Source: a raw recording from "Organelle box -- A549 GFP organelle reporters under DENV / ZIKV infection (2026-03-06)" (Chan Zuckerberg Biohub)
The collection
Live A549 human lung adenocarcinoma cells, each well carrying one GFP-tagged organelle marker, were imaged in 3D every 6 h on a spinning-disk confocal. For each marker there are two uninfected wells, one Dengue-infected well and one Zika-infected well. The archive says only that filming began a few hours after virus was added to the infected wells, and gives no dose.

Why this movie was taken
It is one uninfected control field (well A3), one of 17 control fields for this marker, to set beside the infected fields. It was not chosen for what it shows. Left: GFP-tagged VPS35, a marker for retromer / endosomes, as a maximum projection that may not span the whole cell depth. Right: label-free phase, reconstructed from brightfield, one plane of the same field. Only 4 frames, at 0, 6, 12 and 18 h after the first; 0.353 µm per pixel. Cells can move, divide or detach unseen between frames. Fluorescence is reduced in size and shown with gamma 0.7 and fixed contrast; the brightest parts can saturate. Bleaching, drift and focus are not corrected. Nuclei and membranes have no channel shown. Fields of one well may overlap and are not independent replicates.

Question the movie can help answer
Without virus, how do the VPS35-GFP signal and the cells' number, shape and arrangement compare across the four time points?

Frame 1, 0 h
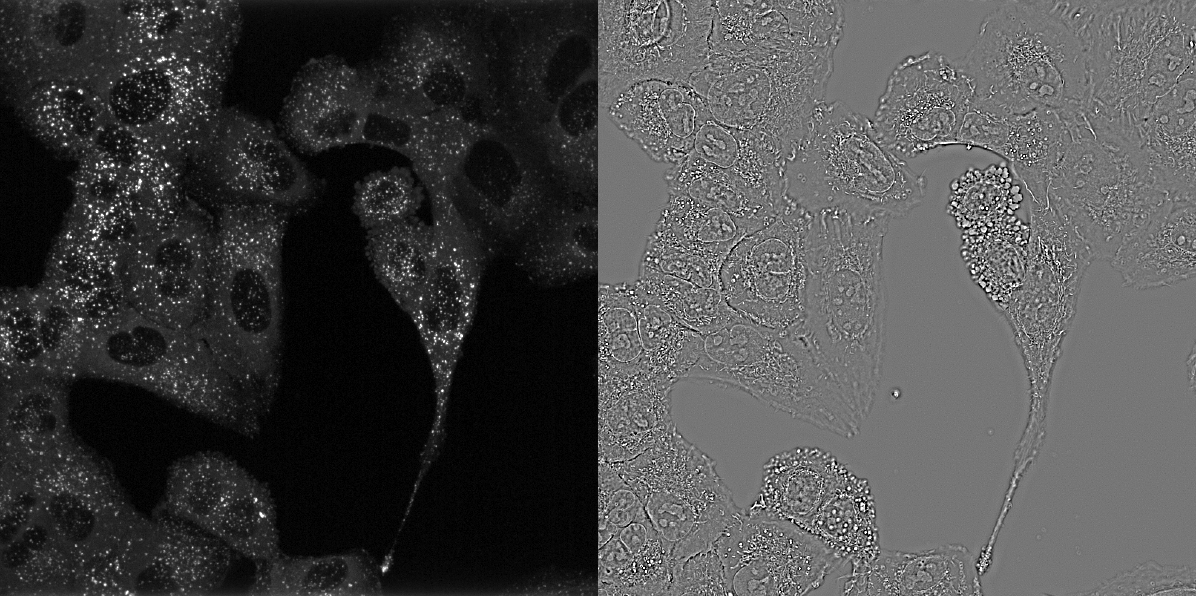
These uninfected A549 lung carcinoma cells are continuously sorting membrane cargo through their endosomes, and VPS35-GFP reports one part of that machinery. VPS35 is the scaffold of retromer's cargo-binding trimer (with VPS26 and VPS29); work in other cells shows Rab7 and SNX3 recruiting it to endosomes, from which cargo goes back to the Golgi or plasma membrane (PMC6031384) instead of to lysosomes. This control will show how much the marker and the cell layer vary without virus.

At the start, both retromer pools are visible: many separate puncta, probably endosomes carrying VPS35, over a diffuse cytosolic haze that leaves nuclei dark. Spots over some nuclei probably lie above or below them in the projection. Punctate signal differs between neighbours, which could reflect expression, endosome load or cell thickness.

The cells form subconfluent epithelial islands, leaving about a third of the field bare; the two upper islands already meet, or nearly meet, at one narrow point. One cell at an island's edge tapers into a process roughly 80 µm long, with retromer puncta along much of it and a bright knot of VPS35 at its tip, which touches or almost touches the lower island. It could be a trailing tail, a tether left as two cells parted, or a protrusion, and one frame cannot decide. Beside it, two cells are studded with round, refractile bodies. Their scalloped outline contains diffuse VPS35-GFP, which points to surface blebs more than vacuoles; they may be stressed or recently divided, yet they still hold VPS35 puncta. A similar granular pair of nuclei sits in the lower island.

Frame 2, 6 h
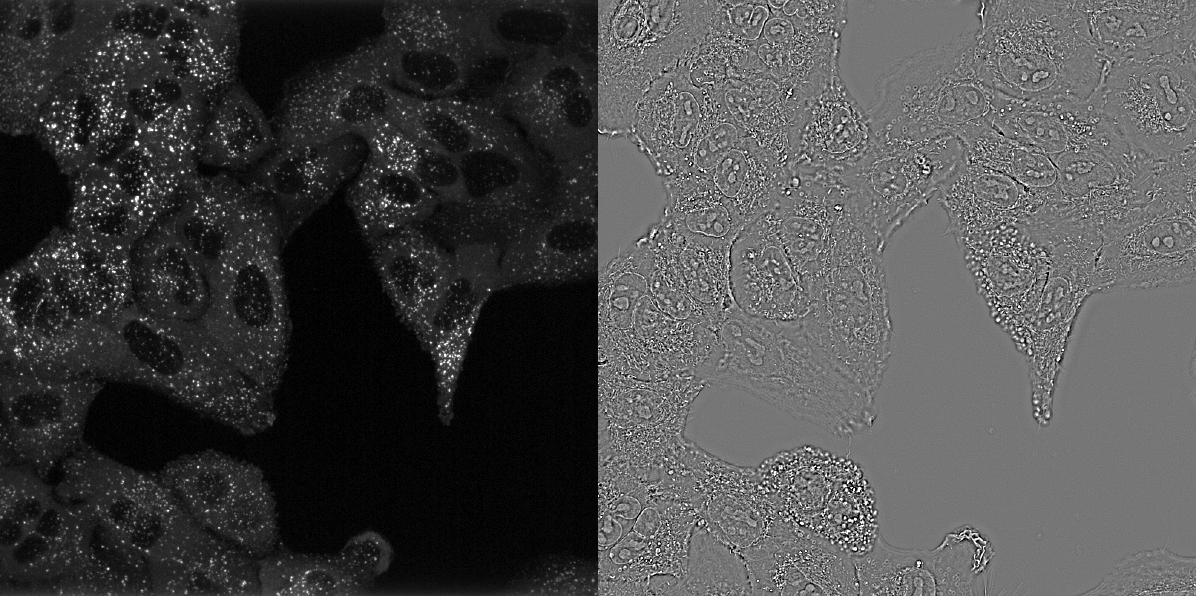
The uninfected epithelium is rearranging while its retromer machinery stays largely the same. The long process has shortened to a stub, its tip drawn back by about 55 µm from the lower island while the cell's nucleus moved only a few micrometres. The process itself therefore withdrew, rather than the cell body crawling away from it. This fits a tail or tether that lost its adhesion and was pulled in by actomyosin, although a withdrawn protrusion remains possible. VPS35 puncta crowd the base of the stub more densely than they filled an equally wide part of the process before, probably because the cell's endosomes are now packed into less space.

The upper islands, which barely met before, are now joined by a broader bridge. A cell with a compact cluster of puncta beside its nucleus occupies the bridge, so crawling and spreading probably closed the gap. Two smaller cells now stand about where one cell with a large nucleus stood, so an unseen division may also have contributed.

Of the two blebbed cells, the outer one has flattened and lost its refractile bodies, while the other keeps a row of them along its free edge. Their recovery argues against death there; re-spreading after division is possible but was not seen. The granular cells in the lower island remain granular, and a nearby cell has extended a ruffled edge.

Puncta over diffuse cytosol, and the difference between bright and dim cells, persist without a clear field-wide shift.

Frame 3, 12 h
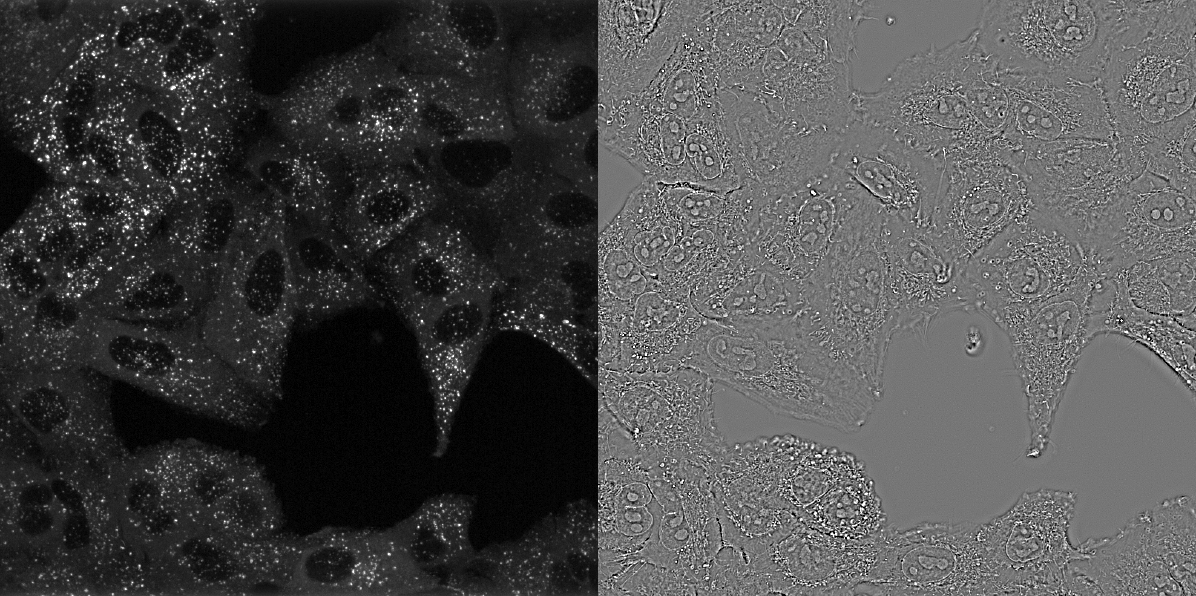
The uninfected islands are merging into a more continuous sheet as cells spread into the remaining space, and bare substrate has fallen from about 30% to under 20% of the field. The narrow bridge is now a broad band of several cells, with thin projections at its free margin. The lower island has extended along the gap, where flat cells replace the ruffled edge. Crawling and spreading probably account for most of this; division may contribute, but no mitosis is visible.

The tapered cell has stopped withdrawing: its tip now lies about 12 µm farther out, and its nucleus has moved slightly the same way. That shows a process that can retract and then extend again. Its VPS35 puncta have thinned at the base of the process, where they were most crowded, while the outermost 10 µm look much as before. The second blebbed cell beside it has now flattened too and lost nearly all its refractile bodies, so that state was apparently reversible. The granular cells in the lower island have not followed: they still carry a scalloped, refractile free edge, so recovery is a cell-by-cell matter.

Retromer still appears as puncta over diffuse cytosol. The strongly punctate group remains strong beside dimmer neighbours, suggesting fairly stable differences between cells, and another strongly punctate cell now borders the gap beside the tapered cell; it probably crawled in from outside the field.

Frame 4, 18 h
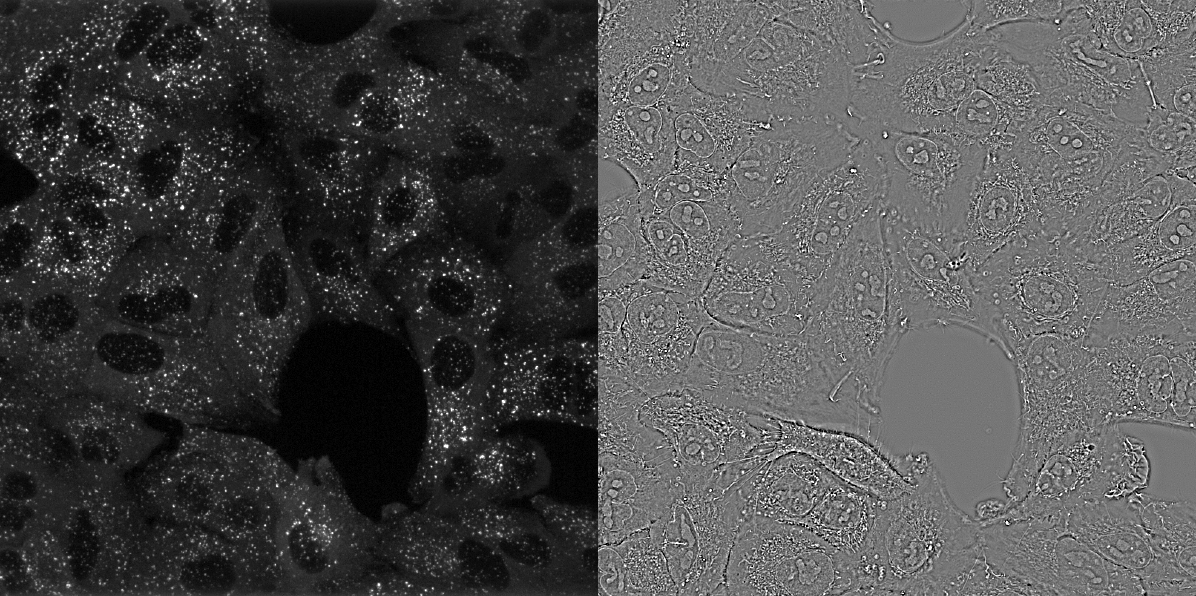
The uninfected cells have nearly completed a sheet, bridging the main gap and leaving less than a tenth of the field bare. The tapered cell has advanced again: its nucleus moved about 14 µm toward the lower island and its pointed process became a broad body reaching that side. Since its withdrawal the cell has therefore been protruding, though this does not settle what the original long process was. Beside it, a compact cell with retromer puncta clustered near its nucleus fills the former opening and spreads a ruffled lamella into the smaller remaining space; it may have come from the lower island, but its path was not seen.

The wedge between the islands has narrowed to a slit, and the gap at the top has shrunk. Along the slit, the granular cells have lost their scalloped free edge, and a thick, elongated ridge with fine fibres at its border lies there, perhaps a cell pulling back or sliding over its neighbours. Ruffles suggest Arp2/3-driven crawling. The main hole is smooth and concave on its upper sides, which could also reflect actomyosin tension, although actin is unlabelled; its lower margin still carries ruffles and lobes. Division may contribute cells, but none is visible.

VPS35 remains punctate over diffuse cytosol, with the thin lamella mostly diffuse, probably because endosomes stay in thicker cytoplasm. Strong differences between neighbours persist, so this control's layer changed far more than its retromer pattern.

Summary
These uninfected A549 cells keep endosomal sorting running while they crawl, spread and join into a sheet. Retromer, with VPS35 as its scaffold, is known from other work to return receptors from endosomes to the Golgi or plasma membrane (PMC6031384). VPS35-GFP marks a diffuse cytosolic pool and puncta that are probably endosomes.

At 0 h the cells form islands that barely meet, and one cell's long, thin process reaches across to the lower island. By 6 h the process has withdrawn about 55 µm to a stub crowded with VPS35 puncta at its base, and a broader bridge joins the upper islands. By 12 h the bridge is several cells broad, and what appears to be the same tapered cell has extended again by about 12 µm. By 18 h its broad cell body reaches the lower island, and the sheet is nearly continuous around the few remaining gaps. Two blebbed cells beside the tapered cell flatten one after the other by 12 h, while granular cells in the lower island stay granular until then and lose their scalloped edge only by 18 h.

Crawling and spreading probably drove most of this closure. Division may have added cells, but none was caught. Retromer stayed punctate over diffuse cytosol throughout, with lasting differences between neighbouring groups of cells.

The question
The movie answers it partly. Without virus, VPS35-GFP shows no clear field-wide change: detected puncta stay at about 61 to 63 per 1000 µm² of cell area in all four frames, the typical level within cells drops only slightly, and dark nuclei and strong cell-to-cell differences persist. Puncta rearrange locally, most obviously in the shortened process at 6 h. The layer changes much more: bare substrate falls from about 33% of the field to 29%, 18% and 7%, and some blebbed cells become flatter.

Nuclei rise from roughly 35 to roughly 50 by eye, but arrivals cannot be separated from births at 6 h intervals. Small intensity changes remain unresolved because of saturation, projection and uncorrected bleaching and focus. One field cannot define control variability: two other uninfected fields, one from this well and one from the other control well, also keep a steady spot density, at a somewhat lower level, but close less of their gap (34% to 20% and 29% to 16%). The field from the other well does show rounded and paired cells that look mitotic, so the lack of a visible division here is probably chance.

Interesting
First, a strongly punctate group of cells persists in the upper left island beside dimmer neighbours, and another strongly punctate cell appears at the right margin from 12 h. The group carries about three times as many bright puncta per area as the lower island, although its diffuse level is only slightly higher. This could reflect endosome load, inherited expression level or cell thickness. I am confident of the heterogeneity but not of its cause. Frequent tracking, volumetric spot counts and total VPS35 staining would test it.

Second, puncta crowd the base of the process when it shortens at 6 h and thin out there as the cell extends, while the thin lamella at 18 h is mostly diffuse. Cell geometry may set endosome spacing, or retromer recycling may support protrusion. The first is more likely. Minute-scale imaging with a volume marker, followed by VPS35 depletion, would separate them.

Third, at 18 h the main gap has a smooth, concave rim on its upper sides but ruffles and lobes along its lower margin. In other epithelia, concave edges favour purse-string closure and convex edges favour crawling (PMC12527913), so both may act around this one hole, though that is only a guess here. Live actin and myosin imaging, laser cuts of the rim, and Arp2/3 or myosin inhibition would test it.

